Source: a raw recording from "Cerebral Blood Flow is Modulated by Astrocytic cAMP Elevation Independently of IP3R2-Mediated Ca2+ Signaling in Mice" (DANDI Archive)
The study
The authors ask whether a rise in astrocyte cAMP changes the diameter of brain vessels in mice, and whether this needs calcium release through IP3R2. In other recordings, astrocytes carry bPAC, an enzyme that makes cAMP under blue light; controls, IP3R2 knockouts, startle and whisker stimulation serve as comparisons.

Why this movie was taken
It is one of several whisker-stimulation comparison recordings, not chosen for what it shows. A control-group C57BL/6j male, 12 weeks, under ketamine-xylazine, received 2 min of whisker stimulation; its start time is not stored. Somatosensory cortex is seen from above with a one-photon macroscope. Albumin-mScarlet labels plasma, so surface vessels are bright. Left: fluorescence. Right: smoothed change from the first 20 s (grey none, white brighter, black dimmer, ±6.5%). Bright lines along both walls mean widening, dark lines narrowing, one of each movement; slow, even brightening of all vessels can come from background bleaching. The clip covers 0 to 318 s in 160 frames, about 2 s apart, each averaging 10 raw frames, so faster changes are blurred. Sideways shifts were corrected and broad brightness changes divided out. Scale not recorded; the view may be rotated or mirrored.

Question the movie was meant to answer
Do surface vessels change in diameter or brightness during the recording, and if so which ones, when and in which direction?

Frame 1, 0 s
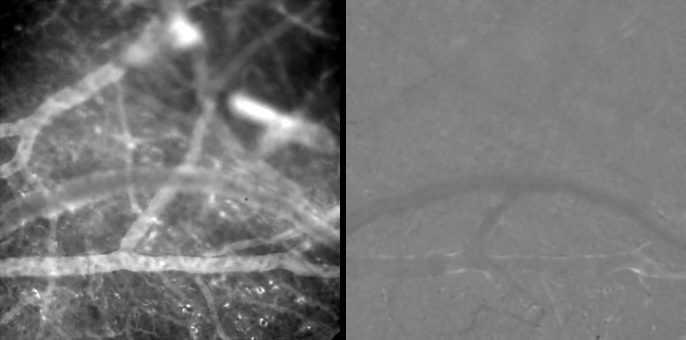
Surface arteries and veins of the somatosensory cortex are seen here through the plasma they carry, marked by albumin-mScarlet. Pial arteries are wrapped in contractile smooth muscle, whose tone sets blood supply to the tissue below. In other work, whisker input makes cortical neurons, and probably astrocytes, interneurons and endothelium, signal this muscle to relax, so arteries widen within seconds while veins change less and more slowly. This control recording asks what the vessels do around two minutes of whisker stimulation, under ketamine-xylazine, which can itself alter tone and reactivity. Stimulus onset is unknown.

The vessels are not perfectly steady even now. The long, sharp-edged straight vessel has bright lines along parts of both walls, so it is slightly wider than its own average over the first 20 s. That motility suggests an artery with spontaneous changes in tone, although an early response cannot be excluded. Its oblique branch is bright along only one wall near the junction, which does not establish widening. The broad arching vessel, probably a vein, and part of the branch are faintly dimmer than their averages without paired wall lines, so plasma signal or background differs there, rather than clear narrowing. The upper vessels are near baseline.

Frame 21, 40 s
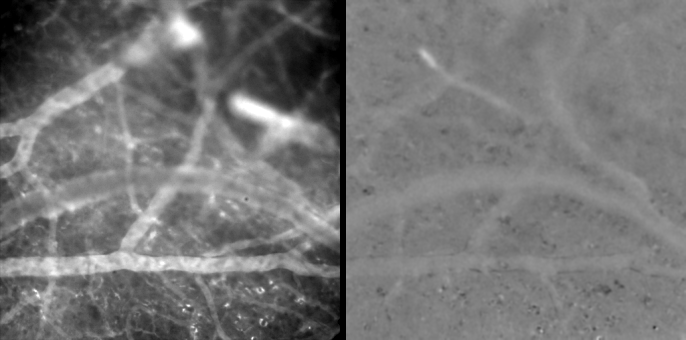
The straight artery goes through a small change in tone: both walls are still bright in places at 6 s, then mostly darken by 14-20 s, as it narrows by about 2%. Some short segments move the other way, and by 40 s the lines are faint. This uneven waxing and waning fits spontaneous smooth-muscle vasomotion better than a sustained dilation, though without the stimulus time a response cannot be excluded. The oblique branch reverses with it, bright at 6 s and dark until about 34 s. The line in its lower part runs along one wall, but its width falls by 1-2% in step with the parent, so slight narrowing is more likely than a shift.

A thin vessel in the upper field brightens sharply at one end, more weakly along its length, in two separate flashes at 34 s and 40 s, each about one frame long and with baseline signal between them. A short dilation too fine to show wall lines could do this, but flashes this brief fit plasma-rich stretches with few red cells passing through.

The arching vessel and its probable tributary brighten slowly and evenly, without wall lines. The arch's early dimness was probably the start of this drift, which bleaching could explain.

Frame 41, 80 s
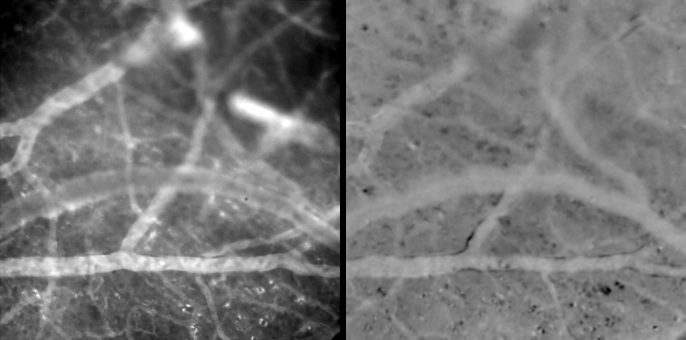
The straight artery dilates abruptly and then contracts, the largest movement so far. A smaller swing comes first: both walls brighten at 44-46 s and it is narrower again by 50 s. At 66-68 s both walls brighten together, the artery widening by 3-4% on one side of the branch junction and about 1% beyond it. By 72-80 s it has contracted past its starting width, by up to about 3% beyond the junction and 1-1.5% on the other side. The oblique branch narrows by nearly 5%, mostly through one wall in its lower part, and dark lines along both walls follow its continuation into the upper field, so the contraction spans this arterial tree.

In most of the other control recordings of this series checked, arteries also start to widen at 62-72 s. The stimulus therefore probably began shortly before 66 s, and this brief dilation is probably the whisker response, though a well-timed vasomotor swing cannot be excluded. The contraction may be smooth muscle overshooting as the dilator signal fades; modelling of mouse arterioles predicts such delayed myogenic rebound [PMC13138759].

The thin upper vessel flashes again at 56 and 72-74 s, so its plasma content keeps varying. The arching vessel and tributary drift brighter without wall movement.

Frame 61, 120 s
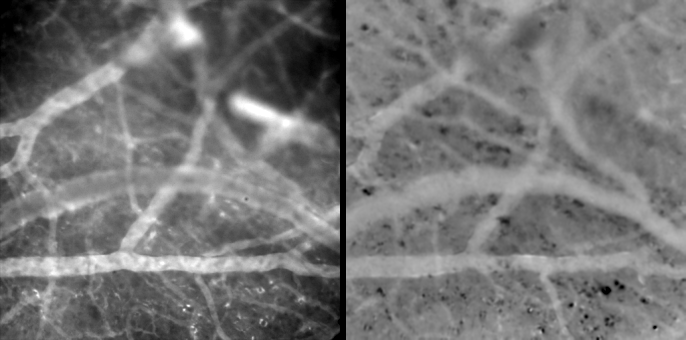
The straight artery and its oblique branch recover from their contraction as smooth muscle relaxes. The artery regains its starting width by about 82 s on one side of the junction and about 100 s beyond it. The branch is slower: the line along one wall is nearly gone by 106 s, and its lower part stays about 1% narrow. The dark streak in the upper field, which fades between 80 and 94 s, lies on the branch's own continuation, so it is the far end of the same contraction relaxing.

Between 94 and 110 s both walls of the artery brighten along most of its length, and by 120 s it is roughly 1% wider than in the first minute. The local bright line beyond the junction at 114-120 s is the strongest part of this wider relaxation. If the sudden dilation at 66 s marked the whisker stimulus, this is the stimulation period, and the slow widening may be its sustained part; slow vasomotion or a small drift in vessel contrast could also give so slight a change.

The fine vessel crossing the upper broad vessel brightens only in flashes, at 90, 102, 114 and 120 s, which suggests passing plasma-rich stretches rather than a lasting change. The arching vessel brightens evenly, without wall movement.

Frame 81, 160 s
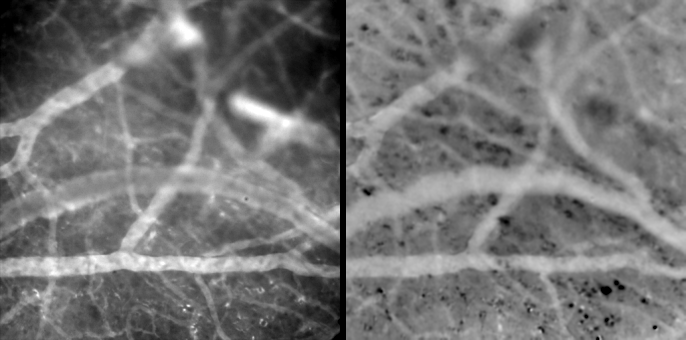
The straight artery stays slightly relaxed and makes only weak swings of tone. It narrows a little along both walls by 130 s, widens in patches by 140-142 s, most clearly in a short stretch beyond the junction and along the opposite wall on the other side, and repeats this at about 148-154 s. Each swing is only 1-2% of its width, smaller than those of the first minute and far smaller than the movement at 66-80 s. Around these swings the artery keeps a calibre about 1% above its first-minute level. If the stimulus began near 66 s, this is the middle of the stimulation, so a small maintained dilation with damped vasomotion is possible. Quiet spells of similar length occur spontaneously in awake mice [PMC12361817], so damping by whisker input is not shown.

The fine vessel crossing the upper broad vessel flashes at 136 and 158 s and is dimmer between, so its plasma or red-cell content still fluctuates.

The arching vessel, its tributary and the oblique branch brighten evenly against the tissue, without clear wall movement. Drift in both probable veins and an arterial branch favours background bleaching over a vessel-specific response.

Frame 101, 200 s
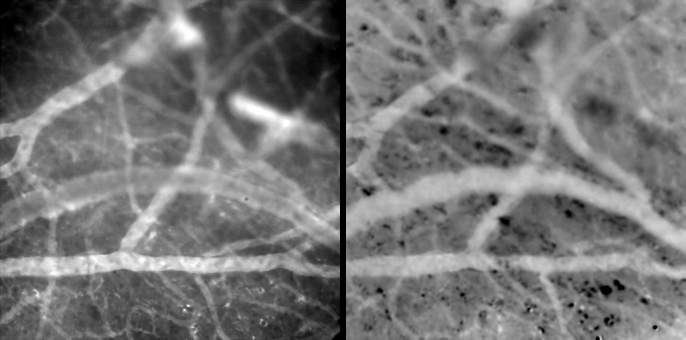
The straight artery loses its slight relaxation and vasomotion picks up. Both walls brighten along most of it, and along one wall of the branch, by 170 s; both then darken by 178 s, rebound partly by 184 s and darken again by 188-190 s. The artery is then about 2-3% narrower than at 170 s and close to its first-minute width, and it stays there until 198 s. Arteries in other control recordings of this series also narrow near 180-190 s, two minutes after their widening, so this probably marks the end of stimulation. Removal of a weak dilator drive would explain it, though one contracting phase of vasomotion would look similar.

A thin vessel in the upper field undergoes a brief, strong change. It steps up at 188 s, peaks at 194-196 s along a continuous path past its crossing with the upper broad vessel toward the oblique branch, and is back by 198 s. Because red cells exclude albumin-mScarlet, a plasma-rich stretch, perhaps after red cells were held up or diverted upstream, could produce this. It is the strongest flash yet in a vessel that has flickered since 34 s, so it probably reflects recurring local flow variability.

The probable veins keep brightening evenly.

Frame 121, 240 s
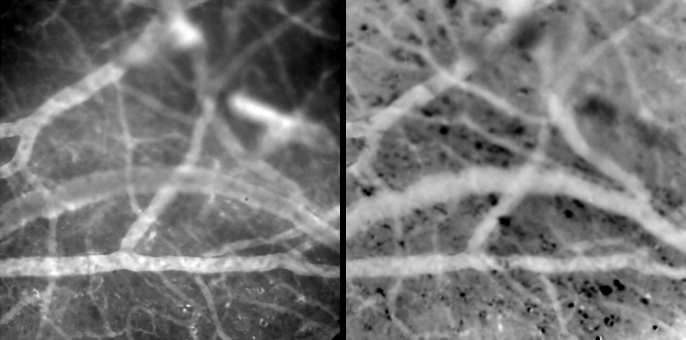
The arterial tree now shows clear, coordinated vasomotion. The straight artery widens at about 204 s, 218 s and 234 s and narrows at about 210 s, 224-228 s and again by 240 s, each swing 2-4% of its width. Lines appear along both walls together, and the oblique branch and its continuation into the upper field change in the same phase, so the fuller and slimmer phases of the branch are real changes in calibre, not shifts of the vessel. Smooth muscle along the whole visible tree is therefore cycling nearly in step, about every 15 s, somewhat slower than the 0.1 Hz typical of cerebral vasomotion [PMC12715225]. These swings are larger than those at 90-170 s. If stimulation ended near 186 s, spontaneous rhythm has returned after it, but natural waxing of vasomotion would look the same. No dilation persists.

The thin upper vessel dims slightly after its strong pulse and flashes again at 240 s. This supports locally variable plasma and red-cell content.

The arch and its probable tributary stay bright and their width does not follow the arterial rhythm, so nothing suggests a delayed venous widening.

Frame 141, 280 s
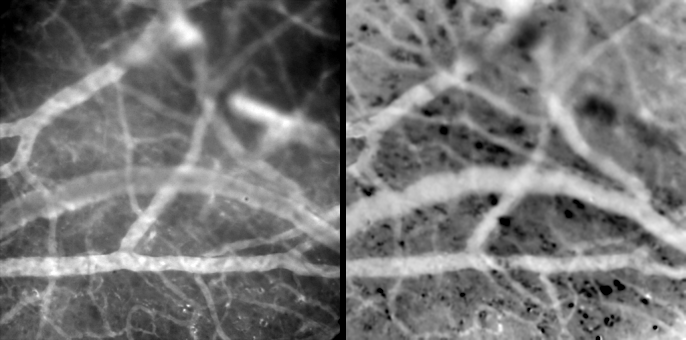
The arterial tree keeps cycling between contraction and relaxation. The straight artery is narrow at about 242 s, wide at 256 s, eases by 262-264 s, widens again at 268 s and narrows by 272-278 s. Both walls take part along most of its length, and the oblique branch and its continuation follow in phase. Each swing is about 2-3% and reverses within seconds, so smooth muscle is oscillating around a stable mean rather than holding a late dilation. The close timing along several branches suggests a shared drive, such as electrically coupled wall cells or small pressure waves, rather than independent local contractions.

The thin upper vessel flashes at 252 and 270 s and is dimmer between. Meanwhile several fine vessels beyond the straight artery stand out more by 280 s, especially one running obliquely from near the junction. These unlinked changes suggest local redistribution of plasma and red cells, or unresolved calibre changes, rather than one field-wide response.

The arch and its probable tributary remain bright without wall movement in time with the arteries.

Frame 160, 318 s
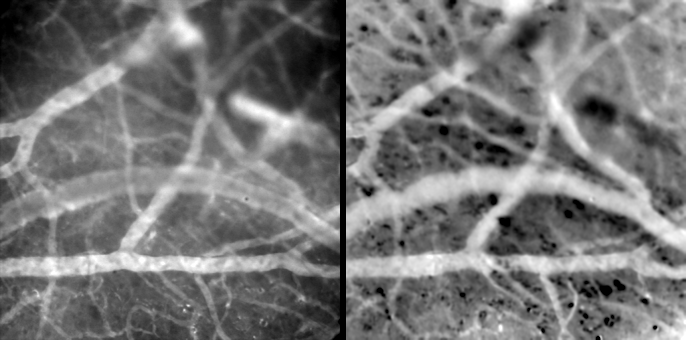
The probable tributary of the arching vein abruptly changes the blood it carries, while its walls show no clear movement. A faint dark core appears at 304 s, and by 306 s the lumen has lost most of its gain from the upper edge of the field down to the arch. Narrow bright margins remain through 314 s, and the whole width is bright again by 316 s, slightly above its earlier level. The margins look like leftovers of the earlier gain around a dimmed core, not widening. Red cells exclude labelled plasma, so a red-cell-rich stream probably passed through. A feeder at the upper edge dims with it but is bright again by 314 s, before the tributary, as expected if plasma-richer blood arrives from upstream. The oblique vessel beside it that stays bright is the arterial branch's continuation, not a feeder. The thin upper vessel, which meets the tributary from the side, flashes strongly at 302-304 and 310 s, so inflow was shifting.

A fine looping vessel beyond the straight artery also brightens from about 282 s.

The straight artery and oblique branch keep cycling together, wide near 288, 298 and 318 s and narrower between, while the arch shows no matching change. The recording ends without sustained dilation.

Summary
Smooth muscle sets the calibre of pial arteries, while surface veins collect blood from many feeders with little active tone. Labelled plasma shows both the vessel walls and, because red cells exclude it, changes in the blood inside. The straight artery was slightly wide at 0-6 s, narrowed by 14-20 s and widened briefly at 44-46 s. At 66-68 s it dilated abruptly, by 3-4% on one side of the branch junction, then contracted by 72-80 s, with its oblique branch narrowing by nearly 5% along with its continuation in the upper field. The artery recovered by about 82-100 s and the branch more slowly. From about 100 to 175 s the artery was roughly 1% wider than in the first minute, with only weak swings. It narrowed between 170 and 190 s, and from about 200 s to the end artery and branch cycled in step, about every 15 s, by 2-4%. A thin upper vessel flashed brighter repeatedly, most strongly at 194-196, 302-304 and 310 s. The arching vein showed no wall movement; its probable tributary lost signal at 306 s and regained it by 316 s. Large vessels otherwise brightened slowly and evenly, probably mainly through background bleaching.

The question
Yes: diameter changes occur in the straight artery and its oblique branch, in both directions and throughout the recording, with lines along both walls. The largest is the dilation at 66-68 s and the contraction at 72-80 s. The probable veins show no clear width change. Brightness rises slowly in all large vessels, with faster local changes in fine vessels and the tributary. The stimulus time is not stored, but arteries in most of the other control recordings checked widen at 62-72 s and narrow near 180-190 s. Stimulation here therefore probably ran from shortly before 66 s to about 186 s. On that reading the response was a brief dilation, a contraction, then a dilation of about 1% that ended with the stimulus. This timing is inferred, so spontaneous vasomotion remains possible, especially for the slow part.

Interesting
1. The dilation at 66 s lasted only seconds and reversed into contraction. In awake mice, blocking NMDA receptors weakens only the late part of the dilation to sustained whisker input [PMC9780254], and ketamine blocks these receptors, so the anaesthetic may have removed most of the plateau. Confidence is moderate in the response, low in the cause. Logged stimulus times and repeats without ketamine would test it.

2. Artery and branch swung nearly in step, weakly at 90-170 s and more strongly after 200 s. Stimulation may damp vasomotion, but quiet and active spells alternate spontaneously in awake mice [PMC12361817]. The late swings are certain, their cause is not; at about five raw frames a second, a heartbeat close to that rate could also appear as a slow swing. Faster imaging, blood-pressure recording and stimulus-free controls would separate these.

3. The tributary dimmed along its centre at 306-314 s, and an upstream feeder recovered before it did, while the thin upper vessel joining it flashed at 302-304 and 310 s. A red-cell-rich stream may have passed down it as inflow shifted. Confidence is moderate, from one event, and unresolved dilation could explain the thin-vessel flashes. Fast imaging with labelled red cells in each feeder would test it.

